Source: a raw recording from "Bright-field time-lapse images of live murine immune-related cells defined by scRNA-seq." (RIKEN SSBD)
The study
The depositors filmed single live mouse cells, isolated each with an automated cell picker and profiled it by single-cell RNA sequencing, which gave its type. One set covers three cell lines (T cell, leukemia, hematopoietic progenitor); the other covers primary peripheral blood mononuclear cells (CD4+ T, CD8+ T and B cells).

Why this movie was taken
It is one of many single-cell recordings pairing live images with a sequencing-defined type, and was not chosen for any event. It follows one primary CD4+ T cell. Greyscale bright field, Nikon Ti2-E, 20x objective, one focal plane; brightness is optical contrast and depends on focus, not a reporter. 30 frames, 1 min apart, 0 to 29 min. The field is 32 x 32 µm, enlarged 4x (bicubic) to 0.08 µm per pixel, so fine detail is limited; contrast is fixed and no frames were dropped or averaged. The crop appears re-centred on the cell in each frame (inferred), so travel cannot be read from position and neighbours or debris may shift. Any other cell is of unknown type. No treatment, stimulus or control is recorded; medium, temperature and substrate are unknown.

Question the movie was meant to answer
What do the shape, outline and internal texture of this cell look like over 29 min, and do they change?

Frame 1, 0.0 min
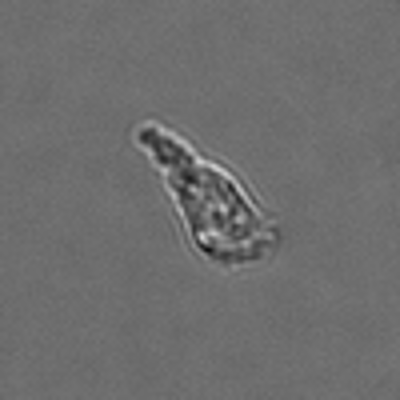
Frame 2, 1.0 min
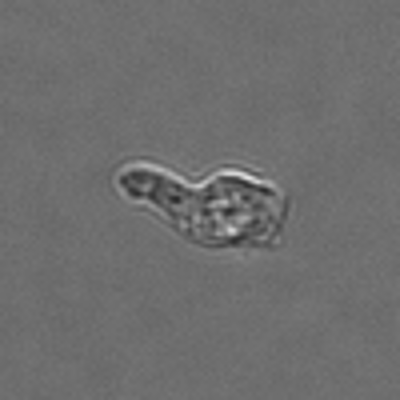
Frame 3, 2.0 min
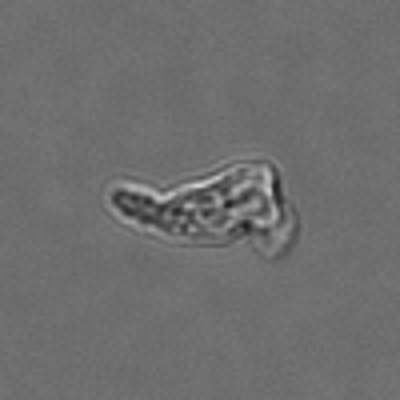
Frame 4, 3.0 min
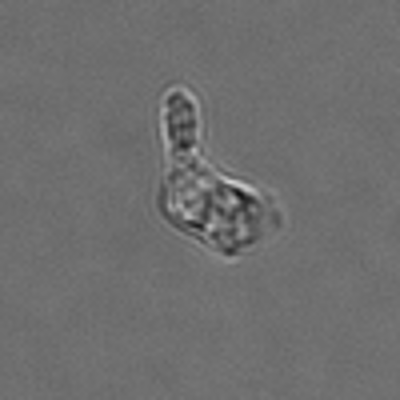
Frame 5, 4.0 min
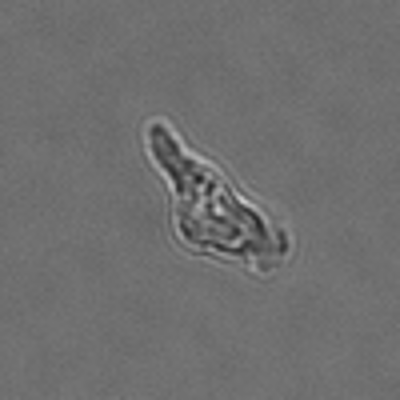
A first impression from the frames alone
Unstimulated T cell switches between two all-or-none states: polarised crawling and rounded near-standstill, each switch taking about 1-2 min. Seen: hand-mirror forms (0-5, 14-17, 29 min) make almost all of the travel, at about 4-14 µm per min. Compact forms about 7-8 µm across (7-8, 10-13 and most of 18-27 min) move 0-2 µm per min. Intermediate shapes are few (6, 9, 22, 28 min). The cell goes from a near-sphere at 13 min to a 14 µm polarised form at 14 min, and from a club at 17 min to a near-sphere at 18 min. Known: T-cell migration is often stop-and-go, and Rac front and RhoA rear modules can inhibit each other. Inference: the cell behaves like a bistable or excitable polarity system near threshold, with no recorded stimulus. The pauses lasted about 7 and 10 min, too few to estimate a dwell-time law.

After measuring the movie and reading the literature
T cell alternates crawling and rounded pauses
In one of six cells examined, a mouse CD4+ T cell moved about 4-14 µm per minute when stretched out and almost stopped when round, changing over within one or two one-minute frames; the other five cells did not show this clean pairing, so it is ordinary run-and-stop behaviour and not proof of a two-state switch.

The tests that a polarity-switch claim needs could not be run: no hysteresis, no seconds-scale sampling, no adhesion or molecular readout, no same-well neighbour. The one general test available came out against it: 0 of 5 other cells show the same clean pairing of shape and speed. What follows holds for one cell of six.

That CD4+ T cell spends part of half an hour as a hand-mirror, with a narrow tail and a broad ruffled front, and part as a near-sphere. Aspect ratio is above 2 in ten frames, below 1.2 in sixteen and between in four, whatever the segmentation threshold. Travel cannot be read from the re-centred crop, so I registered the faint background between frames; debris agrees to a median 0.5 µm in ten steps. Elongated steps are 4.4-14.1 µm/min (n=9) and round steps 0.1-1.8 (n=13), the latter near the error. Rank correlation is 0.81, the highest of 29 circular alignments, though another reaches 0.74. The first reader's observation is therefore confirmed.

Each changeover takes at most one or two frames; its real duration is unknown. The middle is sparsely occupied, so transitions are short compared with dwells. Yet at 9 min the cell half-polarises and rounds again, which is not all-or-none. There are three moving episodes, two cut off by the movie's ends, and two pauses.

Other cells limit the claim. A CD8+ cell stays polarised while moving only 0.5 and 1.2 µm in successive minutes. Another CD4+ cell has eight intermediate frames. Three cells stay round and are still displaced at medians of 3-7 µm/min. All six net paths, and eight of nine elongated steps here, head down-right, so drift or flow may add to the run speed. Against drift alone, round steps here average zero and runs follow the cell's own axis, except at small steps around intermediate shapes. Anchorage while round, with looser attachment while elongated, remains possible.

Enlargement, cropping and one-minute sampling do not create the two shapes, but sampling does make the changes look abrupt. No frames were averaged or dropped.

No source paper was found. The nearest known result is PMC9090490: mouse cytotoxic T cells without chemoattractant have run and stop modes, with running cells longer and thinner. Transient polarisation and intermittent adhesion of naive T cells (PMC10562802) and spontaneous calcium-linked pauses (PMC5747518) are also known. What remains is one clear example in a blood CD4+ cell in a dish.

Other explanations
1) Drift or flow adds to the runs (about 40% that it contributes measurably; about 10% that it largely explains them). For: 6 of 6 net paths head down-right (14-63 deg), three wholly round cells are displaced at medians of 3-7 µm/min, and 8 of 9 elongated steps here head down-right. Against: this cell's 13 round steps average 0.06,-0.03 µm (SEM 0.13, 0.22); a step up-right at 13->14 min and one down-left at 28->29 min. If the round cell is anchored, the zero mean does not exclude flow. 
2) Intermittent adhesion, with round = anchored and elongated = loosely held and partly swept along (about 15-20%). For: naive T cells adhere intermittently on ICAM-1 (PMC10562802). Against: broad ruffled fronts and reorientation. Not excluded without interference reflection imaging. 
3) Artefact of focus, end-on viewing, crop or registration (<5%). Focus varies and rims saturate in several round frames, but the clusters survive four thresholds and debris confirms the speeds in 10 steps. End-on viewing is unlikely for a round state lasting about 9-10 min. 
4) Shared disturbance: not testable, as no same-well neighbour is available. Same-plate pairs (wells and simultaneity unknown) gave speed r=0.42 (p=0.02, p3_22/p3_56) and r=-0.07 (p4_3/p4_17); the first leaves room for a shared cause. 
5) All-or-none states as a rule for these cells: counted against, 0 of 5. The fast round cells may be passive drift, so they speak less strongly than the polarised slow steps of p4_17.

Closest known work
NEAREST: PMC9090490 (opened): mouse cytotoxic T cells without chemoattractant show run-and-stop bimodality at about 150 s, and run-mode cells are longer and thinner. Same: two speed modes tied to elongation, no stimulus. Differs: 3D collagen, cytotoxic cells, stop cells not necessarily spheres, switching at the single-cell level left for future work. Left as new here: only one example, in a blood CD4+ cell in a dish, of repeated full rounding and re-polarisation. 
PMC10562802 (opened): human naive T cells in bright field, scored round or polarised by eccentricity over time; serum gives transient polarisation, CCL21 stable polarity; adhesion on ICAM-1 is intermittent. Same: round/polarised events over minutes. Differs: defined stimulus; serum events give little displacement; human. 
PMC5747518 (opened): spontaneous T-cell pauses (<2 µm/min) without cell contact coincide with Ca2+ signals through Orai1. Differs: human cells, confinement or lymph node; shape was not the readout in the passages read. 
PMC2276041 (opened): unactivated human peripheral CD4+ T cells, 20-50% migrating spontaneously in 3D collagen, the rest temporarily active or spherical. Differs: human, 3D; virtually no spontaneous crawling on 2D collagen. 
PMC6107139 (opened): noisy bistable polarity model for Dictyostelium; a possible mechanism only. 
PMC7850500, PMC4328143, PMC2581918 (abstracts only): excitable actin model; zebrafish stochastic motility switch; Dictyostelium round-slow/elongated-fast.

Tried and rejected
Reading travel from position in the crop (re-centred; replaced by background registration). A false 23 µm jump at 2->3 min, corrected with wider masks and longer lags. Threshold dependence of aspect ratio (none of consequence). Circular-shift test (observed 0.81 is the highest of 29 alignments, but the next is 0.74). Debris check in other movies: only 2 steps each in p4_3 and p3_56 (median difference 0.1-0.2 µm) and none in p3_22, p7_62 or p4_17, so speeds in those three rest on texture registration alone. Speed synchrony with the other movies (rho -0.30 to 0.19) is uninformative because the plates differ. If texture and specks were fixed to the camera and not to the dish, stage drift would enter the speeds; near-zero round steps argue against it in the main movie, but it is not excluded in the others. CD8 movies p8_70 and p4_32 were not opened (limit of five).

